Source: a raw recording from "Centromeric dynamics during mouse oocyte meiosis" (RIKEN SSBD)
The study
A collection of confocal time-lapses of live mouse oocytes in meiosis, made to follow SUMO, PIAS ligases, Sgo2 and PP2A at centromeres, and centromeric cohesion. This is one raw recording of many, not chosen for what it shows.

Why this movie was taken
The file name points to a PIAS1 localisation set for Fig. 1B; other movies film PIAS2, PIAS3 and PIAS4. One oocyte expresses mEGFP-PIAS1. No other treatment is stated. Left panel: fluorescence, a maximum projection of 17 planes 1.5 µm apart, so depth is lost; green is mEGFP-PIAS1, magenta is not named and is probably H2B-mCherry (chromosomes). Right panel: transmitted light, middle plane only. Each panel is about 33 µm wide (0.128 µm per pixel). 215 frames, about 3.02 min apart, from 0 to 645.6 min; the meiotic stage at the first frame is not recorded. 118 frames are missing and black, leaving about 97 usable. Whole-field jumps are probably the microscope re-centring on the chromosomes. Images are smoothed, gamma 0.8, with one fixed contrast per channel for this movie, so a weak channel can show mostly background; bleaching is uncorrected.

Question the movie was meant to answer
Where is mEGFP-PIAS1 in the oocyte relative to the chromosomes, and does its distribution or brightness change during the recording?

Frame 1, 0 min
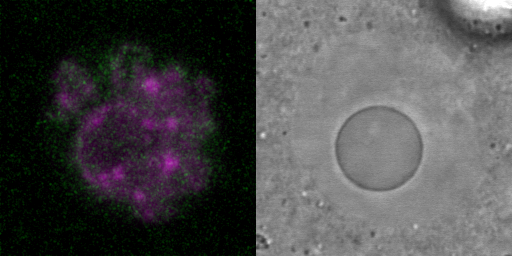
This mouse oocyte is still arrested in prophase I, with its nucleus, the germinal vesicle, intact. In transmitted light, a smooth zone roughly 24 µm across excludes the granular cytoplasm and holds a spherical nucleolus about 11 µm wide. The chromosome marker, probably H2B-mCherry, shows decondensed chromatin spread through the nucleus, with brighter foci that are probably chromocentres, where pericentromeric heterochromatin clusters. Chromatin also curves along the nucleolus, whose interior is dimmer, but it does not form a single tight ring and much of it lies well away.

In oocytes generally, a rise in CDK1 activity ends this arrest: the nuclear envelope breaks down, the nucleolus disperses, bivalents condense and a spindle forms. Homologues separate at anaphase I, while Sgo2-PP2A protects centromeric cohesin so that sister chromatids stay paired until meiosis II.

PIAS1 is a SUMO E3 ligase, which helps attach SUMO to target proteins. The experiment asks whether it associates with chromosomes or centromeres and whether this changes as meiosis proceeds. For now mEGFP-PIAS1 is a nuclear protein: its signal fills the germinal vesicle at several times the level of the surrounding cytoplasm, is weaker over the nucleolus, and extends into nucleoplasm beyond the labelled chromatin. It rises only slightly with chromatin density and does not concentrate at the chromocentres. Most of it is therefore probably held in the nucleoplasm rather than at centromeres.

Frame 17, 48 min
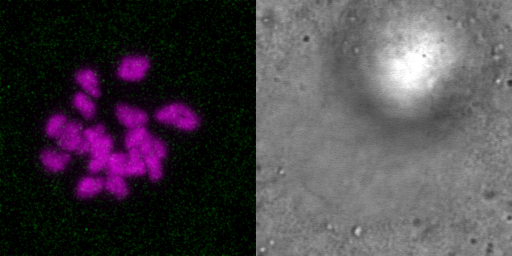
The oocyte has resumed meiosis, and its germinal vesicle has broken down. The nuclear barrier probably failed between 12 and 18 min, when nuclear mEGFP-PIAS1 halved although the envelope's outline was still visible around a large nucleolus. By 21 min that outline was faint and partial and the nucleolus had shrunk to a blur about 5 µm wide; by 33 min only a body about 2 µm wide, perhaps a nucleolar remnant, was left, and it is no longer visible in this plane. This fits rising CDK1 activity, which in oocytes generally disassembles lamina, pores and nucleolus and drives condensin-dependent compaction.

The diffuse chromatin has become a crowded cluster, then discrete thick bodies separated by clear gaps: condensing bivalents, fewer than the expected 20 resolvable because they overlap in projection. One showed an open loop at 39 min, as chiasma-linked homologues can. They are not yet aligned, so this is early prometaphase I.

The nuclear mEGFP-PIAS1 was gone by 33 min. Its loss coincided with breakdown, so dilution into the much larger cytoplasm is the likeliest cause, although degradation could contribute. The faint signal left shows no centromere-like foci, so PIAS1 did not stay on the condensing chromosomes at a detectable level.

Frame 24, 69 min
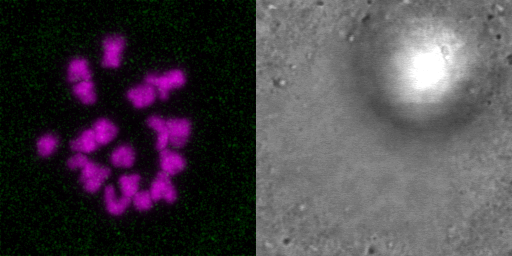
The oocyte remains in early prometaphase I, and its bivalents are spreading apart rather than congressing. The compact cluster lengthened from about 19 to 24 µm along one axis while its width stayed near 20 µm. Most of the loosening was evident by 60 min, and by 69 min gaps had opened within the group, with one bivalent still near the middle. In mouse oocytes generally, microtubules assemble into a ball after envelope breakdown and chromosomes are pushed to its surface, later forming a belt. That probably drives this spreading, although microtubules are unlabelled and projection hides depth, so this is not yet a clear belt.

Continued condensation and individualisation make some outlines clearer. One outer bivalent is an open U and another is branched, as expected when chiasmata hold homologues at different positions. No plate or homologue separation is visible.

mEGFP-PIAS1 is barely detectable and forms no foci on centromeres or arms. Averaged over many grains, its signal is a little lower over the chromosome group than in the cytoplasm several micrometres away, the opposite of recruitment.

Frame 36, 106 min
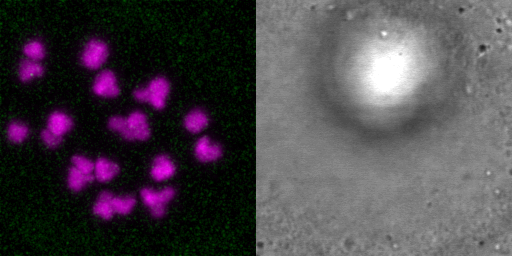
The bivalents are still dispersing, and no plate is forming. The group broadened from about 20 to 27 µm by 94 min, while its other dimension stayed near 23 µm, then held that size to 106 min as individual bivalents kept shifting. The first expansion thus gave way to local rearrangement, as expected if an enlarging microtubule ball carried chromosomes outward and motors and short-lived kinetochore attachments now jostle them. That mechanism is inferred, because microtubules are unlabelled. Bivalents still lie centrally in projection, so a hollow belt remains unproven.

Many bivalents now look like compact bodies about 3 µm across. The open U at the group's edge widened by 81 min, then lost its clear loop, through condensation or rotation. One peripheral body resolved into two between 94 and 100 min; these are probably overlapping bivalents parting, since homologue separation this early is unlikely.

mEGFP-PIAS1 still forms no lasting foci: isolated bright specks over chromosomes do not persist. Its cytoplasmic signal has begun to climb, while the chromosome area stays darker, so the fusion protein is probably being made and is not yet gathering on centromeres.

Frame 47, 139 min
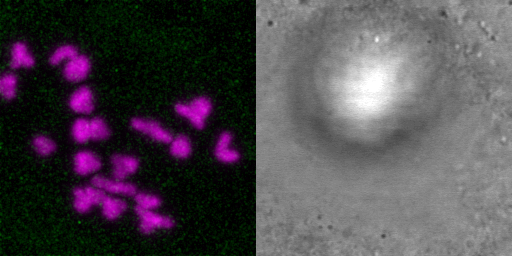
The oocyte is still in prometaphase I, and its bivalents are rearranging rather than forming a plate. The group now spans at least 31 µm, with bivalents reaching the field edge. By 139 min many lie in a bent file around a sparsely populated region. This could be part of a belt around the microtubule ball seen obliquely, but other bivalents lie outside the file and projection hides depth.

Some bivalents now look drawn out. A plump central one was about 5.5 µm long and 3 µm wide at 118 min; a rod about 6 µm by 2 µm lies nearby at 139 min, and a second is roughly parallel. Chiasma-linked homologues pulled toward opposite sides would stretch like this, so tension may be beginning on some bivalents. Rotation could also do it, and the frames at 124 and 136 min are too few to track one bivalent securely. An outer bivalent now shows an open V, and no homologues visibly separate.

mEGFP-PIAS1 forms no foci on bivalents, including the elongated ones, so neither ends nor arms show detectable recruitment. Its cytoplasmic signal keeps rising slowly and remains weaker over and around the chromosomes.

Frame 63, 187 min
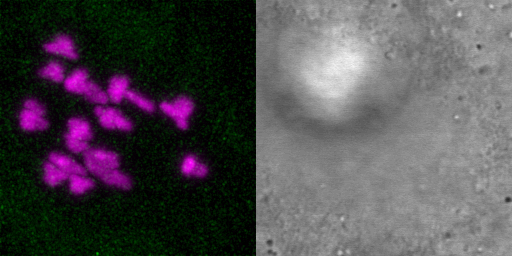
The bivalents have started to gather, reversing the earlier dispersal, and several now lie along a shared direction. The group shrank from about 31 by 25 µm to 27 by 25 µm at 151 min, then to about 24 by 21 µm now, and its bent file has broken up. At 163 min three or four rods, roughly 5-6 µm long, lay nearly parallel, and several elongated bivalents still share that slant. Random rotation would not readily align so many, so this strengthens the case that homologues are being pulled toward opposite poles as the spindle becomes bipolar, though microtubules are unlabelled.

Alignment remains incomplete: the branched bivalent and its V-shaped neighbour, now more compact, still lie outside the main cluster. There is no plate and no homologue separation, so this is still prometaphase I.

mEGFP-PIAS1 still forms no persistent foci on bivalents. Its signal is clearly stronger in cytoplasm 6-10 µm away than over the chromosomes, and both have risen steadily since about 100 min. This fits slow accumulation of the fusion protein outside the spindle region, with organelle autofluorescence a possible contributor to the pattern but a poor explanation for the rise.

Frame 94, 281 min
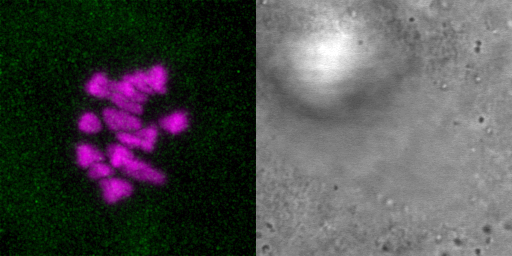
The bivalents are congressing: the oocyte is drawing them into a loose band, most likely the equator of a spindle that has become bipolar. The group shrank from about 25 to 17 µm across by 202 min, partly because the two outlying bivalents rejoined it, then to about 15 µm by 235 min, and it has changed little since. Its other dimension fell only from about 21 to 18 µm.

Rods 4-6 µm long became roughly parallel by 202 min, slanting across the band. That geometry strengthens the case for homologues being pulled toward opposite poles while chiasmata hold them together, with opposing forces and chromosome motors probably centring each bivalent. In mouse oocytes, elongation of the spindle stretches homologue pairs in just this way (PMC12457643). One compact bivalent still lies off the band, the plate is ragged and homologues have not separated, so this is late prometaphase I.

mEGFP-PIAS1 still forms no repeatable foci on bivalents. Its cytoplasmic signal continues to rise and stays weaker around the chromosomes, roughly matching the smooth, granule-poor zone in transmitted light. Partial exclusion of PIAS1 from the spindle region could explain this; organelle autofluorescence could add to it, but would not readily produce the steady rise.

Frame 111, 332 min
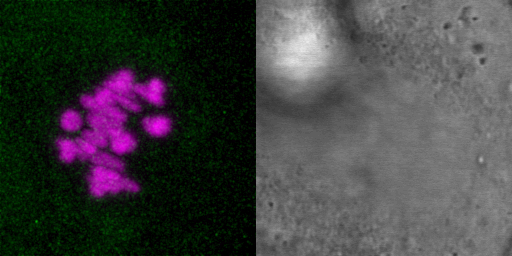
The oocyte is still in late prometaphase I, and its bivalents keep jostling without settling into a plate. The slanted rods at the core stay roughly parallel and by 332 min overlap more, while the group's length falls modestly, from about 18 to 16.5 µm. This fits continued opposing pull on chiasma-linked homologues, although rotation in projection could produce the same crowding. A three-lobed bivalent beside the core kept its form from 290 min, so its homologues are probably still joined.

Two compact bodies flank the band on opposite sides. Their separation rose from about 11 to 13.5 µm by 299 min, then returned to 11 µm. They are probably bivalents awaiting stable bipolar attachment, but one homologue pair that separated early cannot be excluded. Unaligned bivalents would commonly help sustain spindle-checkpoint signalling, which restrains APC/C and delays anaphase; no wholesale separation has occurred here.

mEGFP-PIAS1 forms no lasting foci on chromosomes. Its weaker signal near them persists, with exclusion and cytoplasmic autofluorescence still unresolved.

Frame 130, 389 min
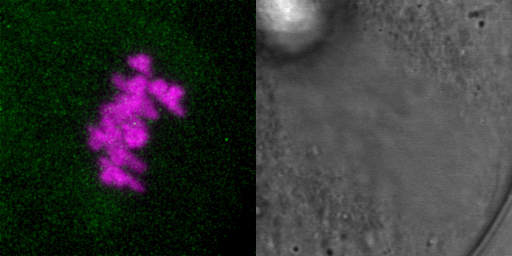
The oocyte has brought its outlying bivalents into the band, nearing a ragged metaphase I plate. By 353 min neither flanking body stood apart, and the group's width fell from about 15 µm to 14 µm then and 12.5 µm by 389 min. Their apparent return favours bivalents gaining bipolar attachment over an early separated pair, though the gap between 332 and 353 min prevents tracking. Tapered rods lie steeply across the band, as expected of chiasma-linked homologues under opposing pull. A hooked group still projects from one side and a compact body caps one end. There is no anaphase.

The chromosomes also moved about 5-6 µm away from the large refractile body, while the cell edge came into view on their opposite side. This may be the start of actin-dependent spindle migration toward the cortex, but the refractile body could have moved too.

mEGFP-PIAS1 shows only single specks over or beside bivalents, in different places at 371 and 389 min. The channel is dark outside the cell, so the cytoplasmic signal is real, though autofluorescence may contribute. Both channels brightened together at about 353 min, so that step is probably optical rather than new PIAS1, and the chromosome area is no longer clearly darker than its surroundings.

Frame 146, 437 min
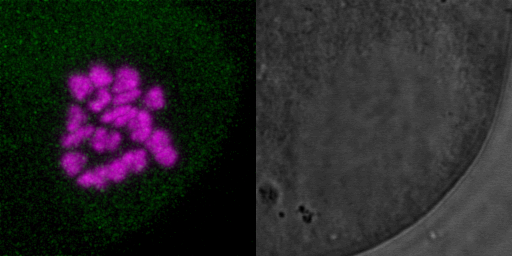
The oocyte's chromosome band has most likely turned toward the viewer, showing a metaphase I plate partly face-on. From 404 min the band opened steadily, with gaps by 413 min and a roughly round array of about 15 by 17 µm by 437 min. Its breadth increased while its longest dimension changed little from 18 µm, and several steep rods gave way to rounded bodies, as expected when bivalents are viewed end-on. Rods lying sideways remain, so real loosening of alignment cannot be excluded. No two opposing chromosome sets have formed, so there is no evidence of anaphase.

The chromosome group's centre is now about 13 µm from the cell edge in this plane, down from about 19 µm, and the refractile body has left the field. This strengthens the case for spindle migration, although cell rolling could contribute to both changes.

mEGFP-PIAS1 still forms no lasting foci on the now better-resolved bivalents. Its faint signal fills the cytoplasm and fades toward the cell edge, while gaps between bivalents stay dark.

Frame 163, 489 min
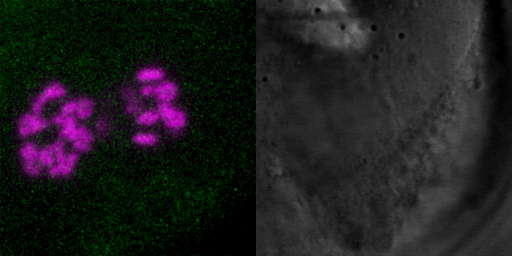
The oocyte has entered anaphase I: its homologues have separated into two chromosome sets. Thick bodies about 3 µm across, still present at 459 min, became many thinner, more numerous ones by 465 min, probably dyads, so onset fell within these 6 min. The sets overlapped until 480 min, then lay about 14 µm apart by 489 min. This supports the earlier face-on reading: initial separation ran largely along the viewing axis, and spindle tilting probably adds to the apparent speed.

In oocytes generally, APC/C activation frees separase to cleave arm cohesin while Sgo2-PP2A protects centromeric cohesin, keeping sisters together. Dim chromatin between the sets could be lagging dyads or chromosomes near the edge of the imaged depth.

A cytoplasmic bulge about 15 µm wide appeared by 471 min, perhaps the beginning of polar body extrusion, although it lay beside the chromosomes in projection and completed cytokinesis is not shown.

Faint mEGFP-PIAS1-channel signal entered the bulge but formed no lasting foci on the dyads or between the sets.

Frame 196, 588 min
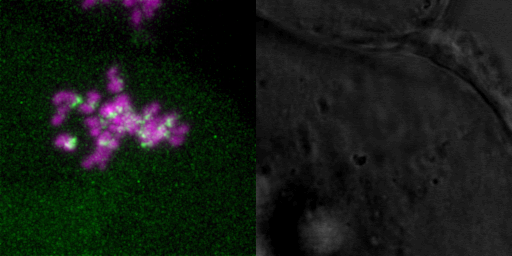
The oocyte has moved from anaphase I into early meiosis II, and mEGFP-PIAS1 now forms clear foci on its chromosomes for the first time. At 507 min the retained set was a round cluster about 10 µm across with only weak diffuse signal. Faint foci had appeared by 525 min and were distinct by 531-543 min, as the set compacted into a dense plate. It then loosened, and by 588 min had dispersed to about 17 by 13 µm, as expected of dyads entering prometaphase II.

On the isolated dyads at 588 min, foci about 1 µm wide sit at one end. Mouse chromosomes are telocentric, so this suits pericentromeric binding, although there is no centromere marker. In a sister oocyte of this set, foci form on the pole-facing ends of stretched bivalents, which supports the centromeric end. PIAS1 might now promote local SUMOylation, although its activity is not reported here. Cytoplasmic signal rose between 507 and 555 min, so accumulating protein may contribute, but the foci grew far more.

A second chromosome set beyond the oocyte's boundary makes first polar body extrusion very likely, supporting the earlier reading of the bulge. Its visible part lacks clear foci, but the field cuts it off. A chromatin-free patch of mEGFP signal, visible from 525 min, lies between the two sets at 588 min, perhaps the remnant of the division's spindle midzone.

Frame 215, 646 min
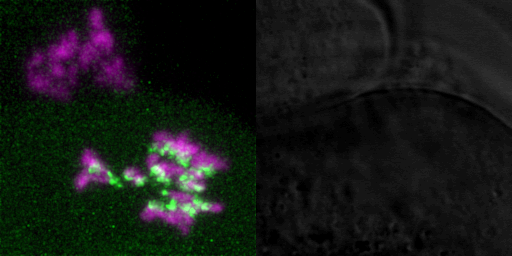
The oocyte is in prometaphase II, and mEGFP-PIAS1 has become much more concentrated at its dyads. Foci strengthened steadily from 594 to 646 min, while nearby cytoplasm rose only slightly and the chromosome marker did not brighten, so local recruitment now explains this better than simple accumulation.

The dyads spread out by 609-625 min. At 625 min several formed a small rosette with foci facing its centre and arms outward, and by 634 min the group had drawn together again. By 646 min foci line the inner faces of the outer tiers of dyads, with arms outward. Telocentric dyads around a forming spindle could take these arrangements, strengthening the pericentromeric reading. They also argue against anaphase II, in which centromeres would lead outward. An outlying body had three arms meeting at one hub of foci at 618-625 min, so it is probably two or more overlapping dyads; from 634 min its foci extend about 2 µm toward the main group, perhaps centromeric chromatin stretched by kinetochore pulling. Outliers on the opposite side rejoined the group by 634-640 min, but no plate has formed.

The polar body chromosomes, now fully in the field, lack foci and look smoother. A slight excess of mEGFP-PIAS1 over them at 594 min has faded, and polar body cytoplasm is less than half as bright as the oocyte's near its dyads. Lower protein supply could therefore explain the difference, as could conditions that differ between the two cells or limited imaging depth.

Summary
The oocyte left prophase I arrest, completed its first division and entered the second. Its germinal vesicle lost its barrier between about 12 and 18 min and was gone by 33 min, and chromatin condensed into bivalents, consistent with rising CDK1 activity. Bivalents dispersed until about 139 min, probably around a microtubule ball, then gathered from about 151 min. Many became roughly parallel rods by 202 min, as chiasma-linked homologues would under opposing pull. Outliers had joined the band by 353 min; a probable tilted metaphase I plate followed, with likely spindle migration toward the cortex. Microtubules are unlabelled, so these forces are inferred.

Homologues began separating between 459 and 465 min, and two sets were distinct by 489 min. In oocytes generally, separase cleaves arm cohesin while Sgo2-PP2A protects sister centromeres. One set was very likely expelled in a polar body. The retained dyads clustered, gained mEGFP-PIAS1 foci between 507 and 531 min, and dispersed into prometaphase II. By 646 min the foci had strengthened, without anaphase II.

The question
The movie answers this well for distribution, less well for cause. mEGFP-PIAS1 began as a nuclear protein, filling the germinal vesicle at several times the cytoplasmic level without concentrating at chromocentres, and left it at breakdown, by 33 min. Throughout meiosis I it formed no lasting chromosomal foci; cytoplasmic signal rose slowly and was mostly weaker around chromosomes, though autofluorescence may contribute. Faint foci then appeared on dyads by 525 min and were distinct by 531-543 min, at one end of isolated dyads at 588 min and on inner faces at 646 min. Three other oocytes of the set also lose nuclear PIAS1 at breakdown and gain foci late; in one, foci sit on the pole-facing ends of stretched bivalents. Mouse chromosomes are telocentric, so pericentromeric binding is the likeliest reading, but no centromere marker confirms it. Low expression could have hidden earlier binding.

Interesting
1. PIAS1 foci appeared here only after the first division, but division is not required: two sister oocytes gained foci on still-joined bivalents. Onset fell at about 475-525 min of recording in all four oocytes, whatever their stage, so elapsed time or accumulating reporter may set it. Late foci nevertheless brightened far more than nearby cytoplasm. Tests: endogenously tagged PIAS1, a centromere marker, and a range of expression levels.

2. Polar body chromosomes lacked foci at 646 min while the oocyte's dyads had them. In one sister oocyte both anaphase sets first carried foci, and those of the outer set then weakened while the oocyte's grew, so foci may be lost or not maintained after extrusion. The polar body's cytoplasm is also dimmer, so low protein or limited depth could explain it. Tests: deeper stacks, measured PIAS1 levels in both compartments, and CDK1 inhibition after foci form.

3. Foci on an outlying group of probably two or more overlapping dyads extended about 2 µm toward the main group from 634 min. This may be pericentromeric chromatin stretched by kinetochore pulling. I am unsure, because overlapping chromosomes could mimic it. Tests: kinetochore and microtubule labels, and brief nocodazole to see whether it recoils.

